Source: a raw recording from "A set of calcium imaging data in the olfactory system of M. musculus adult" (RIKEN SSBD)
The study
In vivo two-photon GCaMP imaging at several levels of the adult mouse olfactory system, comparing activity during nasal airflow (natural breathing, artificial sniffing or continuous flow) and during odors at several dilutions.

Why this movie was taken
It is one trial in a series pairing benzaldehyde or valeraldehyde with periodic or continuous airflow. This one is benzaldehyde 1:100 with periodic airflow, one artificial sniff per 0.6 s (both inferred from labels, the sniff period also from the series' signals). The signal is from mitral/tufted cells, inferred to be dendrites in glomeruli; GCaMP variant not recorded. Both panels show the same 509 x 24 µm strip, 0.66 µm per pixel. Top: fluorescence, gray, fixed contrast, lightly smoothed. Bottom: dF/F against the 47-52 s mean, 4 µm blur: black no change, red +30%, yellow +80%, white +150% or more, blue -25%, cyan -50%. 207 frames, 0.106 s apart, each the mean of 3 scans, cover 47.0-68.8 s of a 76 s recording. Odor times are not recorded; onset near 54 s is inferred from other trials. Detector offset was not subtracted; motion and bleaching are uncorrected, so movement or drift can mimic signal change.

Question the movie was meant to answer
Does fluorescence along the strip change around the odor period, where and when, and does it vary with the sniff cycle?

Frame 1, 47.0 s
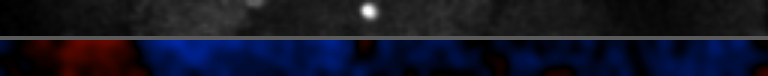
Mitral and tufted cells are the olfactory bulb's output neurons. Each typically sends one apical dendrite into a single glomerulus, where its tuft receives glutamate from the axons of sensory neurons that share one odorant receptor. Depolarization and spikes let calcium into the tuft, and GCaMP brightens as it binds that calcium, lagging the electrical activity. Periglomerular and short-axon cells shape the response by inhibition. Sensory neurons in the nose can also respond to the mechanical force of airflow, so even odorless sniffs may drive some glomeruli. The experiment asks how benzaldehyde changes this airflow-paced activity.

Odor is presumably still absent, and the output neurons are near rest but not uniform. A stretch of neuropil about 50 µm long near one end, the size of a small glomerulus, sits modestly above its own baseline mean, while its neighbor and much of the remaining strip sit slightly below theirs. That boundary could mean that adjacent glomeruli are at different phases of the sniff cycle, though one frame cannot exclude spontaneous activity or slight tissue movement. The compact bright body, about 10 µm across, is probably a cell body with high resting fluorescence; it shows little change from baseline, so its brightness alone does not indicate activity.

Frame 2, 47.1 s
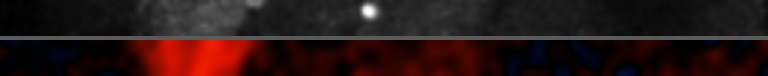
The output-neuron tufts of one glomerulus fire together, probably driven by a single sniff of odorless air. Within about 0.1 s, a block of neuropil roughly 65-70 µm wide, a plausible glomerular width, goes from about 10% below its mean to about 25-30% above it. It brightens as a unit with fairly sharp edges, as expected if its mitral and tufted dendrites share input from one receptor type, with glutamate and electrical coupling helping to synchronize them. Calcium entry during a short burst could produce so fast a rise.

The adjacent stretch that was elevated has meanwhile fallen back to about its mean. This opposite change strengthens the idea that neighboring glomeruli follow the sniff at different phases, but repeated cycles are needed to show it. The bright cell body stays in place, making sideways movement an unlikely cause. The remaining neuropil rises only slightly, through weak activity or out-of-focus light.

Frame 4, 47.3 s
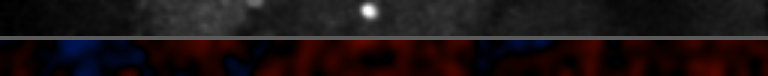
The glomerulus ends its burst and its tufts clear most of the added calcium. Its signal falls from about 25% above its mean to just under 20%, then nearly to the mean, all within about 0.2 s. Calcium entry has probably stopped as the sniff-driven glutamate input waned, perhaps helped by periglomerular and granule cell inhibition, while pumps and exchangers removed calcium. So quick a decline needs a fairly fast indicator and fits a brief event better than sustained firing.

A second stretch of neuropil about 65 µm wide, just beyond the bright cell body, briefly reaches about 15% and weakens again. It starts to rise with the first glomerulus and peaks one frame later, a lag too short to separate from sampling. The tufts lying between the two brighten less than it does, so it is probably a separate, more weakly driven glomerulus rather than out-of-focus light from the first. The bright cell body barely changes, arguing against a whole-field shift, though local axial movement remains possible. Only recurrence about every 0.6 s would tie these transients to sniffing.

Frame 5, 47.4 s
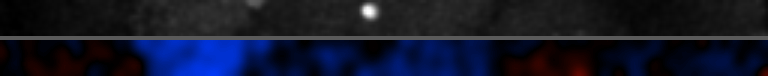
The tufts of the glomerulus that fired first now fall toward a low-calcium trough, dropping in 0.1 s from slightly above their mean to about 15-20% below it across roughly 70 µm. That mean averages active and quiet moments, so their return to it at 47.3 s was not yet rest. Glutamate input has probably paused between sniffs, perhaps with help from periglomerular inhibition; the signal shows less calcium, not hyperpolarization directly.

The neuropil on both sides of the bright cell body sinks more weakly, about 5-7% below its mean, whereas the stretch toward the nearer end rises from just below its mean to about its mean or slightly above. These opposite changes favor glomerulus-specific timing over a uniform brightness change. Still, so steep a fall is fast for calcium clearance reported by GCaMP, and slight axial movement could contribute; the cell body's steadiness argues against sideways shift only.

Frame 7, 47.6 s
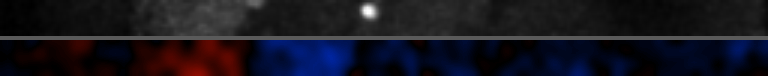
The same glomerulus fires again, probably with the next sniff. Its tufts first sink further, to nearly 30% below their mean, so the level at 47.4 s was not yet the trough, and then jump within 0.1 s to about 10% above it across the same width, still on the rising flank. The two rises are about 0.5 s apart, which at this sampling fits a 0.6 s sniff. One repeat supports airflow-paced glutamate input, but pulsing tissue movement could also recur.

The neighbors keep their own timing. The stretch toward the nearer end is modestly elevated while the main glomerulus is lowest and fades as it fires, much the same order as at 47.0-47.1 s, favoring a real phase difference. Neuropil between the active glomerulus and the bright cell body stays about 10% low, while that beyond the cell body recovers nearly to its mean. These two stretches, which dipped together, are therefore probably separate glomeruli, with input or inhibition ending at different times.

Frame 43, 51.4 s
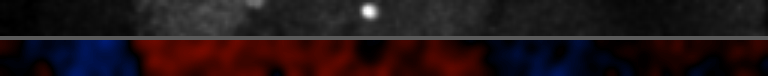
The output neurons are still following what are probably odorless sniffs, with no sustained rise or fall in calcium. The main glomerulus's tufts drop from about 20% above their mean at 50.7 s to roughly 30% below it at 51.1 s, rebound to more than 20% above within 0.2 s, and are fading by 51.4 s. The cycle recurs every 0.60 s. In the same strip under continuous airflow no such rhythm appears before odor, so the pulses of air, rather than heartbeat-like tissue movement, set this pace.

The glomeruli keep distinct phases. Tufts between the main glomerulus and the bright cell body stay elevated at 50.9 s, after the main tufts have emptied, and recover later, lagging by about 0.1 s. The stretch toward the nearer end is roughly in antiphase, peaking as the main tufts are lowest. Different airflow sensitivity or local inhibition could set these delays; airflow responses are known to differ in size between glomeruli (PMC13116878). The glomerulus beyond the cell body rises and peaks with the main one at less than half its size.

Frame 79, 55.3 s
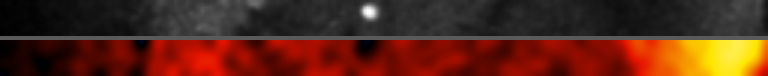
Benzaldehyde has probably reached the nose, turning the weak, airflow-paced rhythm into a strong response across the output-neuron tufts. At 54.6 s the main glomerulus is still about 20% below its mean. One frame later it reaches about +50% and the glomerulus beyond the bright cell body about +75%; by 54.8 s the main one stands at +65%, the tufts between them above +100%, and the stretch next to the far end near +90%. The far end, only weakly rhythmic before, lags by 0.2 s and reaches +120-150% at 55.0 s. The stretch toward the nearer end peaks modestly, near +40%, also late.

At this high concentration, odor probably recruits many receptor types, with affinity, odor access and local inhibition spreading their peaks over 0.3 s. By 55.3 s most tufts have fallen to about +10-25%, but the far end holds about +70-85%, partly because it peaked later. The main glomerulus declines smoothly from its single peak. The cell body dims by about a seventh for one frame just before the rise, then brightens by about a quarter, so a small tissue jolt may accompany the odor; it cannot explain responses this large, staggered and glomerulus-specific.

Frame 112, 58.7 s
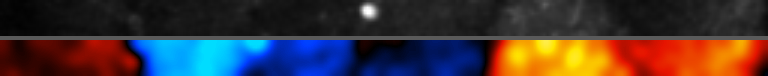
The odor response resolves from a near-global onset burst into opposing glomerular states, still probably with benzaldehyde present. The main glomerulus never fires a second burst: it sinks through its mean near 55.6 s and by 58.7 s sits 40-45% below, lower than its odorless troughs and with its rhythm nearly gone. Its neighbor toward the cell body fails more slowly, with sniff-locked bursts shrinking from about +105% to +80, +50 and +25% before it too is held 10-20% below its mean. Inhibition from cells recruited by active glomeruli could do this, as could adaptation or block of their sensory neurons. In other mouse recordings, suppressed calcium in these tufts nearly always came with reduced glutamate input (PMC8059884), which favors the sensory side.

Meanwhile the approximately 80 µm stretch next to the far end swings each sniff from about +20-35% to +110-130%, combining sustained and sniff-locked drive. The far end follows 0.1-0.2 s later, its peaks halving. The glomerulus beyond the cell body fires briefly and earlier, shrinking to about +40%, and the nearer end now bursts each sniff to about +30%. Sharp borders and opposite signs argue against bleaching, though local focus drift remains possible.

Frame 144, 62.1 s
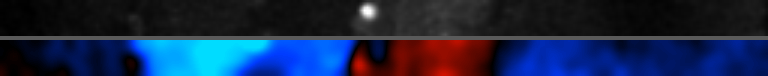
The output neurons have moved into a third state, probably because benzaldehyde has left the nose, though the offset time is unrecorded. After a last burst near 60.5 s, one expected sniff passes with no burst in any glomerulus, and by 61.0 s even the glomerulus beyond the cell body lies over 20% below its mean. Both stretches toward the far end have lost their sustained and sniff-locked drive and stay about 10-15% low; adaptation could also silence them.

The glomerulus beyond the cell body then fires harder with each sniff, about +75% at 61.3 s and +100% at 61.9 s, leaping from about +10% within 0.1 s and back near +15% by 62.1 s. The nearer end bursts weakly in step with it. Residual odor on a sensitive receptor, or release from inhibition, could explain this rebound. Under continuous airflow the same tufts stay about 20% low after benzaldehyde, so the rebound needs air pulses, and residual odor alone is a weaker explanation.

The main glomerulus stays about 45% below its mean with almost no rhythm, and its neighbor about 25% below. Suppression that outlasts the far end's activity makes that activity an unlikely sole source of ongoing inhibition. The cell body has crept about 0.5 µm but kept its brightness, arguing against wholesale focus loss.

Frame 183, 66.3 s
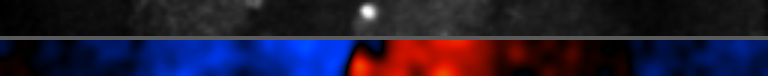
The sniff rhythm is returning to the output neurons, glomerulus by glomerulus, probably as benzaldehyde clears. The main glomerulus, almost flat 45% below its mean at 62.1 s, regains small bursts from about 63 s that grow with each sniff until it swings from about -35% to +5%. Its peaks stay below odorless levels, so recovery is partial. The glomerulus beyond the cell body climbs to about +120% at 62.5 s and still reaches about +95%, weakening the idea that its inhibition alone silenced the main one; slow recovery of adapted sensory neurons is a better guess.

The stretch next to the far end also resumes firing near 63 s, growing to about +40% each sniff, while the far end stays nearly flat. Airflow or residual odor could drive this. The neighbor between the main glomerulus and cell body stays 10-25% low, with only small peaks, perhaps through lasting inhibition, adaptation or focus drift.

Timing has not reset: the main tufts now rise 0.05-0.1 s after those beyond the cell body, and the nearer end rises almost with them rather than in antiphase.

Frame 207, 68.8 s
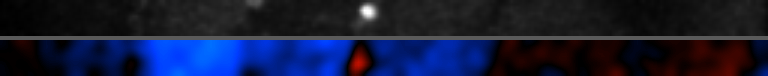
The output neurons are now back in step with the sniff, though not fully reset. The main glomerulus again swings from about -35% at 68.3 s to more than +25% at 68.5 s, close to its odorless range, before emptying to about -30% by 68.8 s. Its sensory input has probably recovered from adaptation or inhibition. Its neighbor also reaches its mean at each peak, so its earlier depression was not simply permanent focus loss.

The glomerulus beyond the cell body has weakened from about +95% to about +40%, still above its odorless peaks, and the next stretch reaches about +20-30%. Residual benzaldehyde or lasting sensitization could explain this. The tufts beyond the cell body begin to rise a frame before the main ones, and the neighbor now leads the main glomerulus rather than following it, so timing remains altered. The far end regains a weak early rise.

The cell body still lies about 0.5 µm from where it began, so the small changes along its edges partly reflect this shift rather than calcium.

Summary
Mitral and tufted cells carry the bulb's output. Their tufts in each glomerulus receive glutamate from sensory neurons sharing one receptor, shaped by local inhibition, and GCaMP reports the resulting calcium. From 47 to about 54.5 s, in presumed odorless airflow, the main glomerulus swung from about -30% to +25% each sniff, while neighbors kept weaker rhythms at other phases. At 54.7-55.1 s, probably as benzaldehyde arrived, nearly all tufts fired within 0.3 s. They then diverged. The main glomerulus fired once and was held 40-45% below its mean, its neighbor faded over about five shrinking bursts, and the roughly 80 µm stretch next to the far end fired about ten sniff-locked bursts. Near 60.8 s, probably when odor ended, one expected sniff drew no burst anywhere. The glomerulus beyond the cell body then fired its strongest bursts, about +120% at 62.5 s, and declined. The stretch next to the far end and the main glomerulus resumed from about 63 s, and the main one recovered most of its rhythm by 68.8 s. A repeat trial shows the same sequence.

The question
The movie answers it largely. Fluorescence clearly changes along the strip, differently in each glomerulus: compare the modest odorless pattern (47.0-51.4 s), the staggered onset (54.6-55.1 s), opposing excitation and suppression (58.7 s), the rebound at 61.3-62.5 s and incomplete recovery (66.3-68.8 s). The rhythm repeats every 0.60 s and is absent before odor in continuous-airflow trials of the series, which ties it to air pulses. The kymograph's stretch next to the far end follows odorless sniffs by only about ±3%, against bursts above +100% in odor. Without recorded odor or sniff times, exact latency and absolute phase cannot be assigned. The cell body jolts briefly at onset and then creeps about 0.5 µm, too little to explain the main responses. Percentages are probably underestimates, since the detector offset remains.

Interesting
1. The glomerulus beyond the cell body fires harder after benzaldehyde than during it, and the next stretch resumes after 2 s of silence, at up to +40%, although it barely followed odorless sniffs. Neither rhythm appears after odor under continuous airflow, so air pulses are needed. Release from inhibition, recovery of sensory neurons, or responses to falling concentration, known in some mouse mitral and tufted cells (PMC6397952), could contribute. I am confident of the pattern, not the cause. A photoionization detector at the nose, blank trials and imaging of sensory terminals would separate these.

2. The main glomerulus loses its airflow rhythm during benzaldehyde and stays suppressed after the far end's response stops. With valeraldehyde it keeps a reduced rhythm, so the silencing depends on the odor. Sensory adaptation or block, or lasting inhibition, could do this; adaptation after long odor exposure has been traced to the sensory neurons (PMC4585128). I am confident that it is not only focus drift. Imaging sensory axon terminals in the same glomerulus, with a reference dye and local GABA receptor blockers, would test this.

3. Glomerular timing changes after benzaldehyde. Before, peaks were spread around the sniff, with the nearer end in rough antiphase to the main glomerulus and the neighbor trailing it by 0.1 s; afterward most glomeruli peak within about 0.1 s of each other, and these lead the main one. The repeat trial shows the same and valeraldehyde trials do not. A reset of the sniff clock could not alter relative timing. I am moderately confident that the change is real; its cause, lingering odor or altered circuit state, needs faster imaging with recorded airflow.

